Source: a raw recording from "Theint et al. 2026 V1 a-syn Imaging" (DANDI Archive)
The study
Lewy body dementias involve alpha-synuclein aggregates in cortical neurons and impaired visual perception. The authors injected primary visual cortex (V1) of Thy1-jRGECO1a mice with alpha-synuclein pre-formed fibrils, which seed aggregates, or a control solution, and imaged the awake mice through a cranial window over the following months.

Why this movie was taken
It is one of many recordings made to measure spontaneous and visually evoked activity; nobody chose it for what it shows, and it may be uneventful. Awake, head-fixed mouse, black screen, no visual stimulus, 8 months after injection; the file does not say which injection. Two-photon imaging of upper-layer V1, exact depth not given. jRGECO1a brightens in neurons and their processes when they fire; it does not report aggregates. Left: fluorescence, fixed contrast. Right: same field, dF/F against each pixel's 30th percentile in this clip, 0% black to +70% white, smoothed; faint flickering grain is photon noise. Recorded at 10 Hz, 4 raw frames averaged (0.4 s per frame), 150 frames, 0 to 59.6 s, an excerpt of a longer recording. Pixels 1.1 µm. Frames rigidly aligned; motion in depth remains, bleaching uncorrected; view may be rotated or mirrored.

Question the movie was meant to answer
Which cells or processes in this field change in fluorescence without visual stimulation, when, how often, and how much together?

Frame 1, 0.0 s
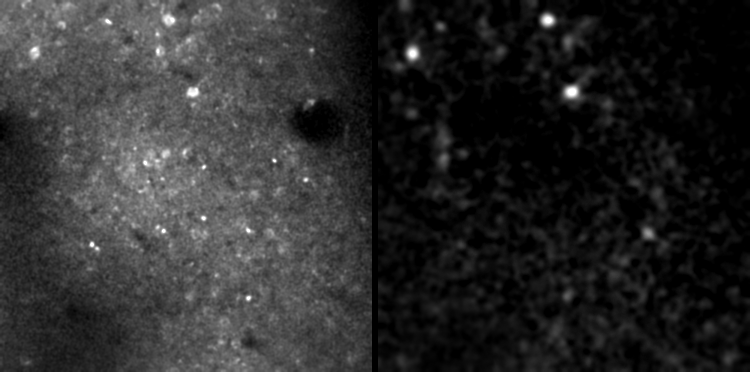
This is a patch of upper-layer V1 in an awake mouse, where excitatory neurons sit in a dense mesh of dendrites and axons. When a neuron fires, calcium enters through voltage-gated channels and jRGECO1a brightens; the signal rises quickly and then decays over some hundreds of milliseconds, so 0.4 s frames blend the spikes of a burst. With the screen black, activity must come from recurrent cortical input, thalamic drive and shifts in arousal or movement. The recording asks which neurons fire under these conditions, and whether they fire together; in the wider study, this tests whether seeded alpha-synuclein alters cortical activity.

At the start, activity is sparse. Three compact, soma-sized bodies are well above their own baselines and also bright in raw fluorescence, so these neurons have probably just fired, though their onset precedes the clip. A fainter spot and a weak elongated streak may be a less active cell and a process. The surrounding neuropil is near baseline, which argues against a strong population-wide event now. Many small, bright puncta show no matching dF/F, so they are probably stable deposits, such as lysosomal indicator or lipofuscin, rather than firing cells. The round dark gap is probably a blood vessel.

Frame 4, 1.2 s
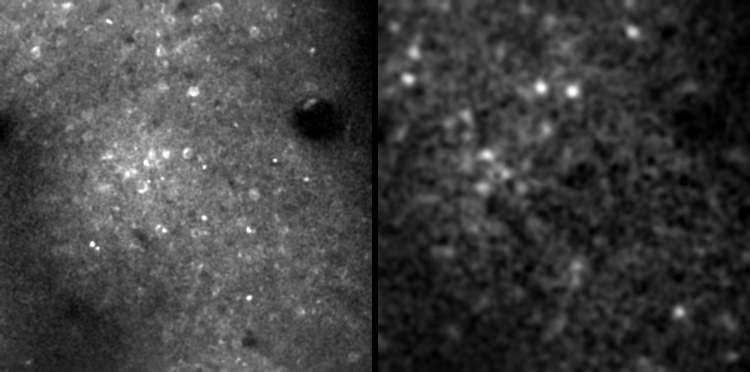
The network moves from a few cells firing independently to a broader, shared activation. The three early neurons go their own ways: one has largely decayed by 0.4 s and another by 0.8 s, while the third stays bright through 0.8 s before dimming. At 0.4 s that neuron also shows two faint diverging processes, probably dendrites carrying calcium from backpropagating spikes.

Neuropil is lowest at 0.4 s, rises slightly by 0.8 s and clearly by 1.2 s, when a cluster of neurons brightens together, along with scattered cells elsewhere. Several show the ring shape of cytoplasmic indicator around a darker nucleus. Shared synaptic input, perhaps linked to arousal or movement, could recruit both the somata and the mesh of axons and dendrites, but behaviour is not shown. The stable puncta change little and the vessel stays dark, making a large depth shift less likely, though a small one could contribute. The earlier quiet was therefore brief.

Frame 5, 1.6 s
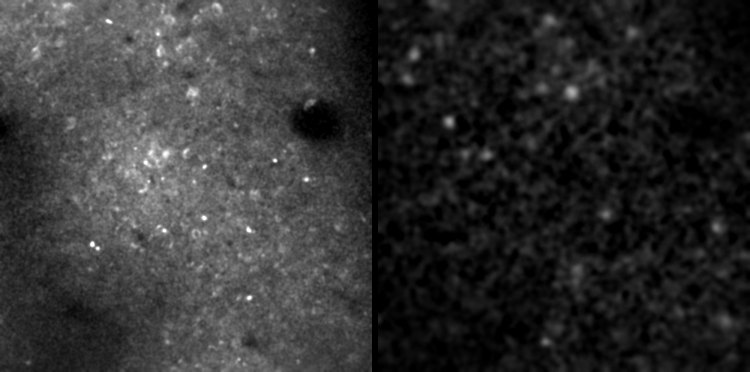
The shared activation fades quickly: within one frame the neuropil across the field loses about half of its rise, and most of the clustered neurons lose their signal, leaving one of them faintly bright. The common drive to somata, axons and dendrites has therefore probably eased, and calcium is being pumped and buffered away. Individual neurons follow different courses. Of the two bright neighbours, one fades strongly while the other stays well above baseline, as expected if it fired more or later. Another neuron, barely above baseline at 1.2 s, now brightens as neuropil falls, so its activity is not simply tied to the population signal; a few weaker spots also appear elsewhere.

A halving in 0.4 s is not too fast for this indicator: in Thy1-jRGECO1a mice, the signal of V1 neurons halves within about 0.11 to 0.18 s after a visual response (PMC6181368). The inert puncta keep their brightness as the neuropil falls, so a depth shift is not needed to explain the drop. Clearance after weakened input is the simpler reading.

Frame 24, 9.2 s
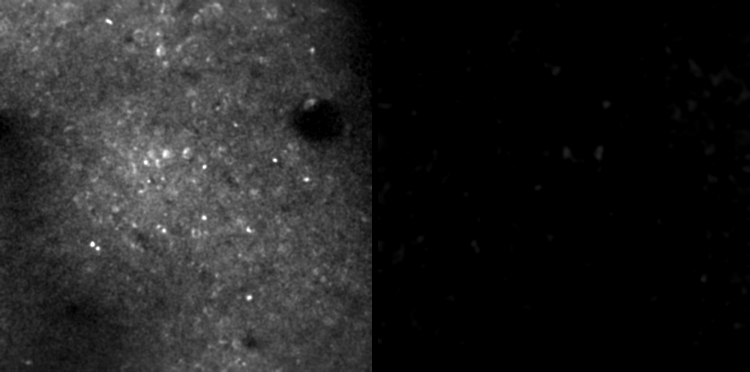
The network cycles from quiet to a second shared activation and back. Neuropil sinks below baseline at 2.4 and 2.8 s, then recovers in small, uneven steps. The neuron that outlasted the first event is nearly dark at 2.0 and 2.4 s and returns only weakly from 2.8 to 4.8 s, as a few further spikes would produce. The neuron that brightened at 1.6 s dips with the trough, then stays raised from 3.2 to 4.4 s, and one of the neurons active at the start flares again for one frame at 3.2 s, so firing resumes in single cells before the population.

Neuropil rises more clearly from 5.2 s and peaks at 6.8 s, slightly lower than at 1.2 s but with more somata. One neuron, active since 5.2 s, brightens further with about ten others. Few match the cells bright at 1.6 s, so similar population events may recruit different neurons. Another neuron lights up at 5.6 s but is dark at 6.0 s, showing firing outside the peak. By 8.0 s two participants retain weak signal; after a minor rise at 8.4 s, neuropil stays below baseline and at 9.2 s the field is nearly silent.

The steady puncta look the same at the peak and in the trough, which favours shared drive over depth motion, perhaps an arousal or movement fluctuation.

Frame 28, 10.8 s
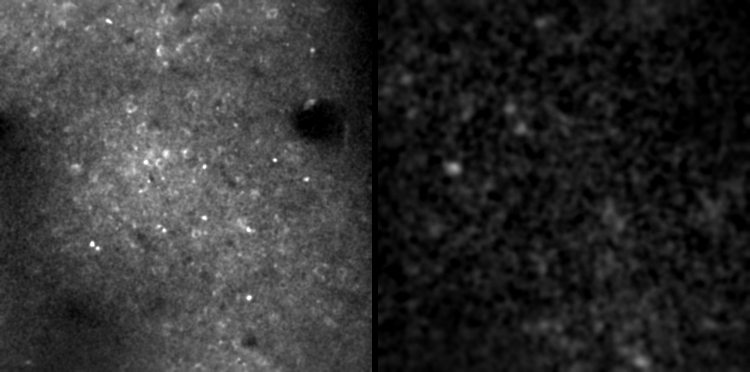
The network leaves its trough and a third shared activation begins. From 9.2 to 10.0 s the neuropil stays below baseline, with only faint, brief spots; at 10.4 s a slight rise appears in part of the field, and by 10.8 s axons and dendrites brighten weakly almost everywhere. One soma, barely detectable at 10.4 s, becomes the brightest at 10.8 s, so it probably fired a burst as the common input arrived. Two neighbouring ring-shaped neurons and another cell near the field edge rise more weakly, so few cells have visibly joined so far.

The stable puncta keep the same brightness and pattern through the trough and the rise, so the plane imaged has not changed much and both states probably reflect real calcium. Rings that stand out more at 10.8 s belong largely to neurons filling with calcium, while the central cells look softer because the neuropil around them has brightened. Movement or arousal could have delivered the input, but behaviour is not shown.

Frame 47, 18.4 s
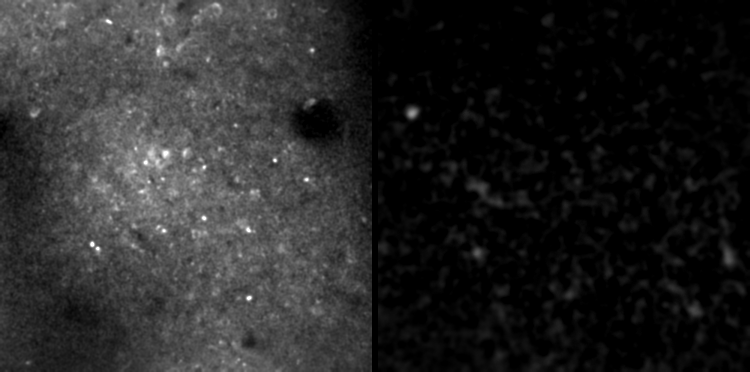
The third shared activation waxes and wanes for several seconds, then fades, leaving individual neurons firing on their own schedules. Neuropil is highest around 11 to 13 s, falls by 13.6 s, stays moderately raised from about 14.8 to 16.8 s, then sinks to baseline by 18.4 s. The soma that led at 10.8 s is brighter at 12.0 s and still active at 13.6 s, probably through repeated spiking, but is nearly gone by 14.4 s.

One of the two neighbours that rose weakly at 10.8 s bursts repeatedly: it flares at 12.4 s, returns at 14.0 s, is strongest at 16.0 s with a clear cytoplasmic ring, and fades by 17.2 s. The cell beside it joins only at 16.4 and 16.8 s, so their peaks are staggered. At 16.8 s a scattered group on the vessel side of the field also flares together, two of them from near baseline and gone by the next frame. Brief shared input to that region is the likely cause.

A neuron near the field edge lights up at 12.0 s and again at 18.4 s, with neuropil first high, then low. Recurrence in both states points to firing that the population signal does not dictate.

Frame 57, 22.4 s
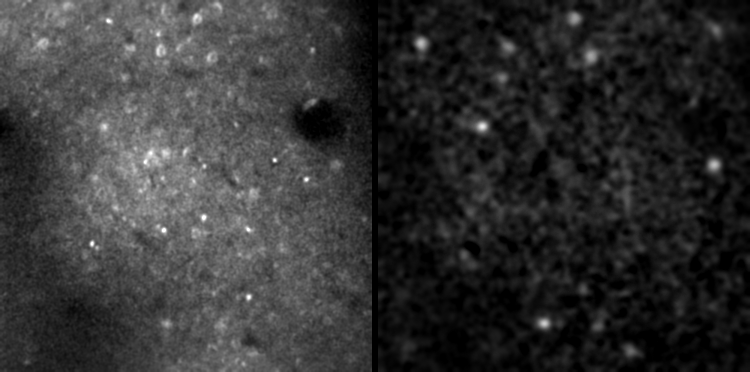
The network leaves another trough for a fourth shared activation, with individual neurons firing before it. At 19.2 s one soma brightens strongly while neuropil is low; by 19.6 s it is dimmer and a neighbour is weakly active, although neuropil is at its lowest, so these cells probably fired without strong population drive.

By 20.4 s neuropil rises across the field and a central neuron flares, its ring bright in raw fluorescence, then is dark by 21.2 s. The edge neuron active at 18.4 s goes silent, rekindles at 20.4 s, is brightest at 21.2 and 21.6 s, then disappears by 22.4 s. Its rise while neuropil dips at 21.2 s suggests repeated spiking on its own schedule.

At 22.4 s about ten mostly different somata are raised. However, several stable puncta dim as cytoplasmic rings sharpen elsewhere, and puncta should not follow spiking. Depth motion therefore probably contributes to this turnover, so I cannot count it all as new recruitment.

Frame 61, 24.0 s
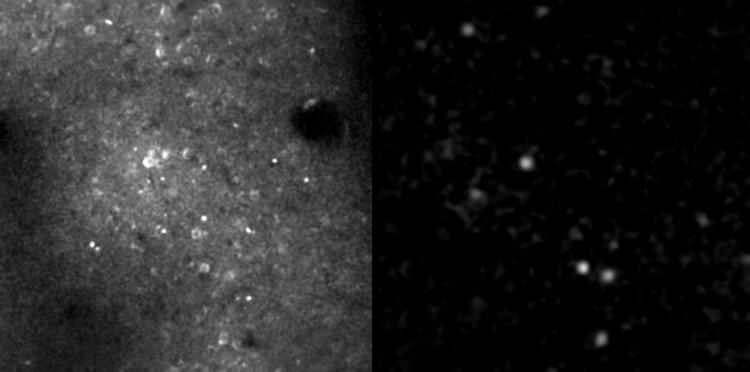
The fourth shared activation hands over from one set of neurons to another, then collapses. Two neurons in one part of the field are bright at 22.8 s and have faded by 23.2 s, as neuropil drops by about half. Neuropil does not recover at 23.6 s, yet two neighbouring neurons flare together and a third, already active at 23.2 s, reaches one of the strongest signals so far. A neuron in the central cluster climbs from 22.8 to 23.6 s, as repeated spiking would produce. Different cells therefore probably respond at different moments, and the strongest bursts come as the common signal is already waning.

By 24.0 s neuropil is just below baseline, yet the central neuron and the neighbouring pair remain clearly raised, with calcium left from their bursts or still entering. Another soma, bright from 22.4 to 23.2 s, vanishes within one frame, which is possible when the indicator halves its signal in under 0.2 s (PMC6181368).

The puncta were altered at 22.4 and 22.8 s and had recovered by 23.2 s, so a depth shift makes the first half of the handover uncertain. It does not explain the later bursts or the collapse, when the puncta are steady.

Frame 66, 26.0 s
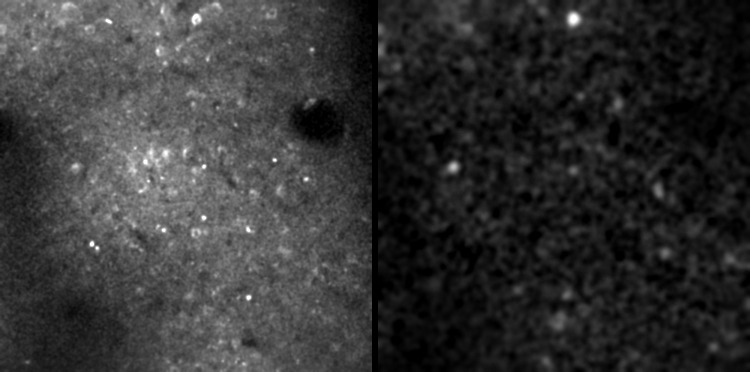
Individual neurons now fire in succession while the common signal swings from frame to frame. The central neuron stays bright at 24.4 s, fades over the next two frames and is gone by 25.6 s. This graded decline suggests its burst ended and calcium was cleared. The neighbouring pair fades mainly by 24.8 s. The soma that led the third activation at 10.8 s, beyond the edge of the central cluster, returns at 24.8 s, peaks at 25.2 s as neuropil falls to baseline, and is almost the only active cell in the 25.6 s trough, so its burst probably did not need strong population drive.

By 26.0 s another neuron, undetectable one frame earlier, flares with a bright cytoplasmic ring, as expected from an abrupt burst, and the recurring soma is again raised. Neuropil rises with them, but a smaller rise at 24.8 s vanished within one frame. The puncta hold steady through these swings, so they more likely reflect brief shared input than depth motion. My numbered activations were still too tidy, and I would not yet call this a fifth.

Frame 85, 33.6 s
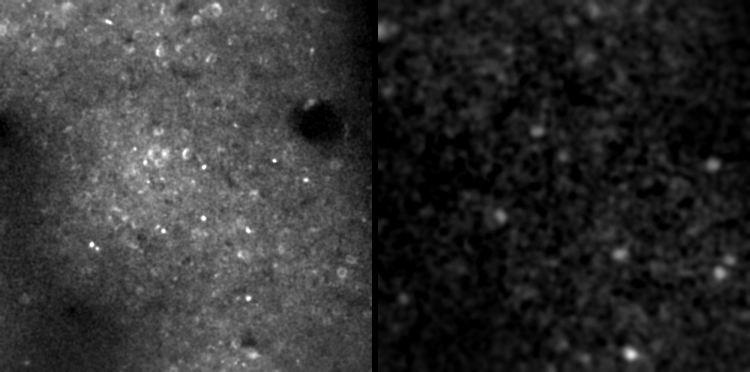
The network stays active for several seconds, with two broad peaks of neuropil at 27.6 and 30.4 s, the second about as high as any before. The neuron that flared at 26.0 s is weak by 27.2 s, when another soma brightens strongly beneath a broken line of spots and neuropil glows more on that side. At 27.6 s the soma is joined by a neighbour and by several distant neurons, one of which flares very strongly, so axons, dendrites and scattered cells share a rise. It drops to baseline by 28.0 s and resumes.

Single strong flares follow in two different neurons, at 29.6 and 31.2 s, the second with neuropil only modestly raised. At 30.4 s a cell near the field edge peaks with the neuropil, and it flares again at 33.2 s. Three or so neurons, among them one near the vessel side, stay raised for seconds at a time.

That persistence needs caution. From 26.8 s the inert puncta settle into a different pattern of brightness and keep it, so the focal plane has shifted slightly. Cells that were dark before may now lie better in focus, including the soma of 27.2 s, which was last bright during the brief depth shift at 22.8 s. Their frame-to-frame flares are probably firing; their sudden, lasting visibility is not secure evidence of new activity.

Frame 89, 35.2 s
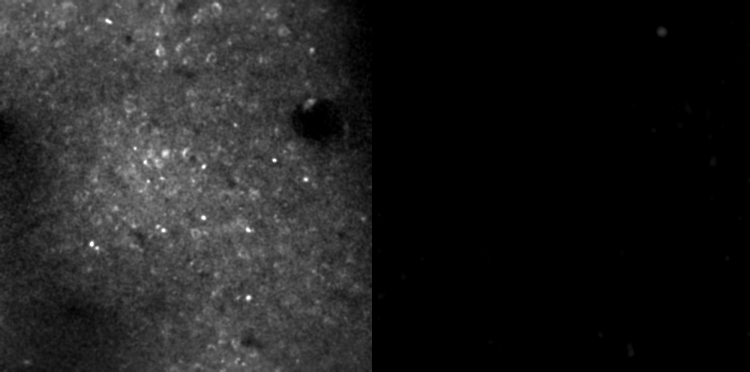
A brief shared rise, with a local group of neurons joining late, gives way to the deepest trough so far. Neuropil is raised at 34.0 and 34.4 s. At 34.4 s the neuron above the vessel that flared at 29.6 s flares again from near baseline, among the strongest single bursts yet, then fades through 34.8 s to a faint remnant at 35.2 s: the fast rise and slower decay expected of a burst followed by calcium clearance. In the same frame, several adjacent somata above the central cluster brighten together, probably through common local input, and are weak by 34.8 s. Another neuron near the field edge stays bright from 33.6 to 34.8 s, suggesting repeated spiking.

The collapse takes two frames: neuropil falls just below baseline at 34.8 s and about 12% below it at 35.2 s. The grain disappears from the dF/F view only because values below baseline are drawn black, so its loss says nothing about focus. The puncta stay as bright and sharp as before, so common input has probably withdrawn across the whole field, and the sustained neuron's loss is plausibly an end to its firing.

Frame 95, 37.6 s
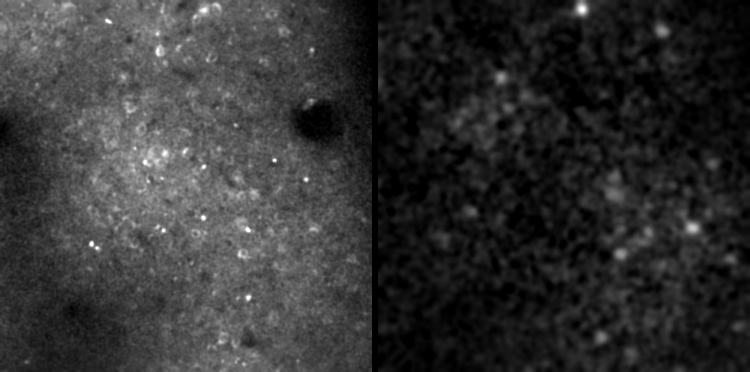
The network climbs out of its deepest trough in steps, with a few neurons active before the shared rise. A soma below and to one side of the vessel, already modestly raised in earlier seconds, returns at 35.6 s, weakens as neuropil dips at 36.0 s, and brightens strongly at 36.8 and 37.2 s before fading by 37.6 s. Another, nearer the vessel, is also raised at 35.6 and 36.0 s. Spiking that intensified as common input returned could explain the first cell's course, and its ring becomes clear in raw fluorescence.

Neuropil rises across the field only from 36.8 s, and neurons then peak in turn: one near the field edge at 36.8 s, one above the central cluster at 37.2 s, then two others at 37.6 s. Both of the last climb over two or three frames rather than flaring at once, so they probably fired repeatedly. The neuron above the vessel, lost at 36.0 s, is weakly raised again by 37.6 s, perhaps from a few further spikes. Diffuse glow around two groups suggests local input as well.

The puncta keep one pattern through the trough, its partial rebound and the rise, so the recovery is unlikely to be a change of depth.

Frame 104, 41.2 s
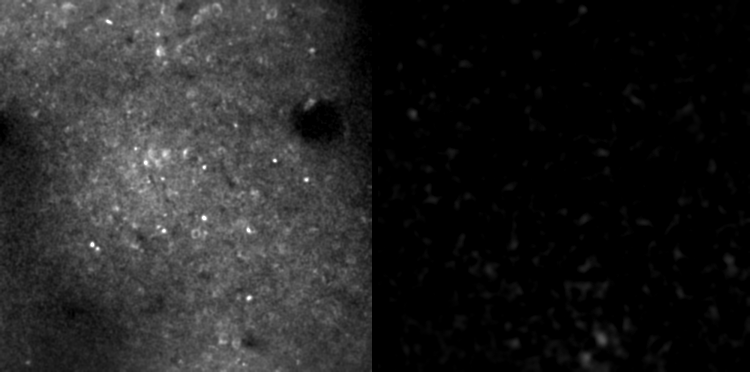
The shared rise lasts until about 40.0 s as neurons take turns firing, then gives way to another deep trough. One soma above the central cluster is active from 37.6 to 38.8 s, weakens at 39.2 s, brightens strongly at 40.0 s and is faint at 40.8 s. That fits repeated bursts, with calcium entering again before the previous load has fully cleared. Near one edge, two close neighbours peak at 38.4 and 38.8 s, then another cell flares at 39.2 s. At 40.0 s a neuron beside the cluster, weak at 39.6 s, is the brightest in the field, also bright in raw fluorescence, and has nearly vanished by 40.8 s.

The puncta change most at 40.0 s and their contrast drops, so a brief depth shift coincides with these two flares. The neuron beside the cluster was also bright in earlier frames with a shifted plane, so refocusing may add to what is probably a burst.

Neuropil is most broadly raised at 39.2 s, not when the strongest soma appears, so individual spiking only loosely follows the common signal. It withdraws unevenly by 40.8 s; at 41.2 s almost everything is below baseline except weak signal near the small dark gap. By then the puncta have steadied, so this collapse more likely reflects withdrawn input.

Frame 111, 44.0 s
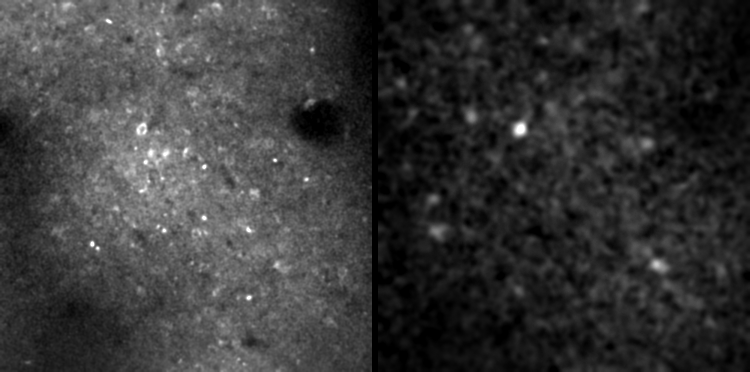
The network falls into a trough as deep as the one at 35.2 s, then re-emerges as neurons fire in sequence. At 42.0 and 42.4 s neuropil lies 10 to 12% below baseline and almost no soma rises above it. The puncta stay bright and sharp throughout, so the plane is unchanged and withdrawn common input probably silenced much of the mesh of axons and dendrites. Weak firing could still go unseen, because the dF/F view draws everything below baseline as black.

Neuropil has returned broadly by 42.8 and 43.2 s, with a few weakly active somata, most of which fade by 43.6 s. As neuropil dips at 43.6 s, an edge neuron flares briefly and several neighbours above the central cluster brighten. One of these neighbours then intensifies strongly at 44.0 s, its cytoplasmic ring vivid in raw fluorescence, while another close by fades. A distant neuron also climbs from faint to bright over these two frames. Such opposite courses among close neighbours favour cell-specific bursts, probably riding on renewed shared input.

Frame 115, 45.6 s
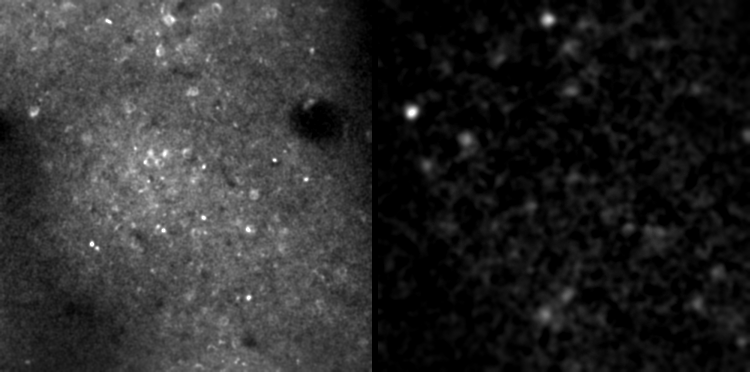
The common signal peaks and then withdraws, while single neurons keep firing in turn, one of them more strongly than any cell so far. The neuron that flared above the central cluster at 44.0 s is almost gone at 44.4 s. That is compatible with calcium clearance, because this indicator can halve its signal in less than 0.2 s (PMC6181368). Neuropil is most broadly raised in that same frame, when few somata are bright.

At 44.8 s a close neighbour of that neuron flares for one frame. The edge neuron that flared at 43.6 s rises abruptly too, is brightest at 45.2 s, about 1.5 times its local baseline above the surrounding tissue, and is still very bright at 45.6 s, although neuropil has by then fallen most of the way to baseline. Repeated spiking probably drives and sustains it without strong population drive. Near another edge, one neuron fades between 45.2 and 45.6 s as its neighbour brightens. A weaker soma on the far side of the central cluster persists from 44.4 to 45.6 s, again outlasting the shared rise.

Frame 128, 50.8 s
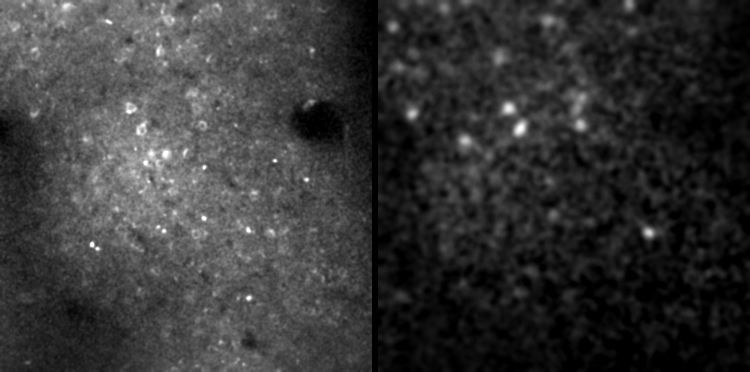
Neurons fire strongly while common input is weak, then the network drops into a trough in which one neuron keeps firing. Of the two brightest neurons at 45.6 s, one intensifies at 46.0 and 46.4 s and stays bright at 47.2 s, suggesting a sustained burst, while the other declines more slowly with small rebounds. At 46.4 s another soma brightens with a thin process, probably a dendrite carrying calcium from backpropagating spikes. At 46.8 s a neuron below the vessel flares from near baseline, one of the two strongest bursts so far, with a vivid cytoplasmic ring, and is much weaker by 47.2 s.

By 48.0 s almost every signal is lost, and neuropil reaches its lowest level, about 13% below baseline, at 48.4 and 48.8 s. In those frames the soma with the process fires again, soma and dendrite both sharp, and it decays through 50.0 s. A bright, focused neuron inside the trough, with steady puncta around it, argues that the silence of the neuropil is real rather than a loss of focus.

Neuropil rebounds from 50.4 s and by 50.8 s is stronger on the side containing the central cluster. Two neighbours above that cluster flare with vivid rings, probably through shared local input, as the earlier soma fades.

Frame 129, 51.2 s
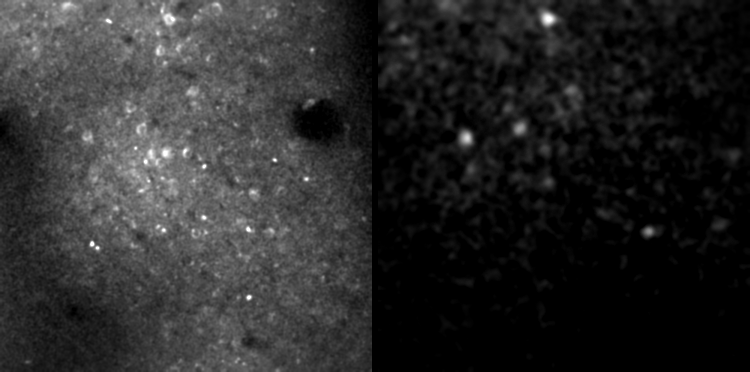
The common signal withdraws within one frame of its rebound, while activity passes to two other neurons. Neuropil falls below baseline across the half of the field beyond the central cluster but stays modestly raised on the opposite side. Of the two neighbours that flared together at 50.8 s, one is almost gone and the other is dimmer but still clearly raised. They may share input, but the lingering cell probably fired more or later.

Against this fall, a neuron beside the cluster intensifies, and another near the field edge goes from faint to the brightest in the field. Both have clear rings in raw fluorescence, as expected if new spikes drove calcium in faster than it was cleared.

The puncta and the outlines of the neighbouring cells hardly change between the two frames, so the turnover and the one-sided neuropil loss are probably real. Input seems to have withdrawn from one part of the field before the other, perhaps because different groups of axons fell silent at different times.

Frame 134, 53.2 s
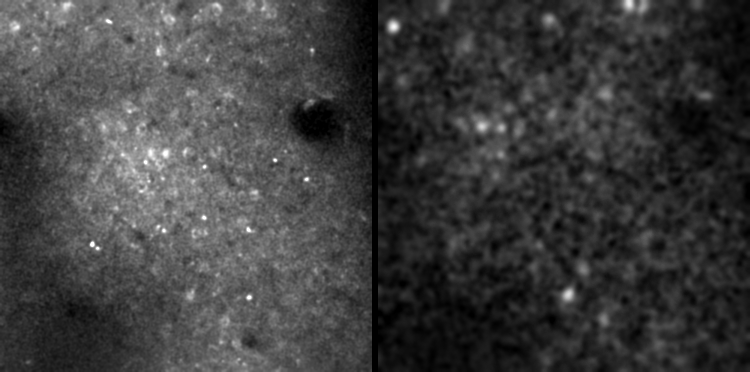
The network drops into another near-blank trough for about a second, then a shared activation returns with mostly different neurons leading. The two neurons intensifying at 51.2 s lose nearly all their signal by 51.6 s, and at 52.0 and 52.4 s, with neuropil 10 to 12% below baseline, only tiny, faint spots remain. Common input has probably withdrawn, and this fast indicator can clear a burst's signal within a frame (PMC6181368). The puncta and a ring below the central cluster remain visible through the trough, so it need not involve a change of depth.

Neuropil recovers weakly at 52.8 s and strongly at 53.2 s, among its highest levels, as expected if axons and dendrites share renewed input. A corner neuron goes from faint to very bright over those frames, while a close pair at one edge and a soma on the far side flare abruptly. Several neighbours above the central cluster rise together, possibly through local input. The edge neuron that led at 51.2 s returns only weakly. Leadership has therefore changed again, which suggests that each population event samples a different subset of neurons.

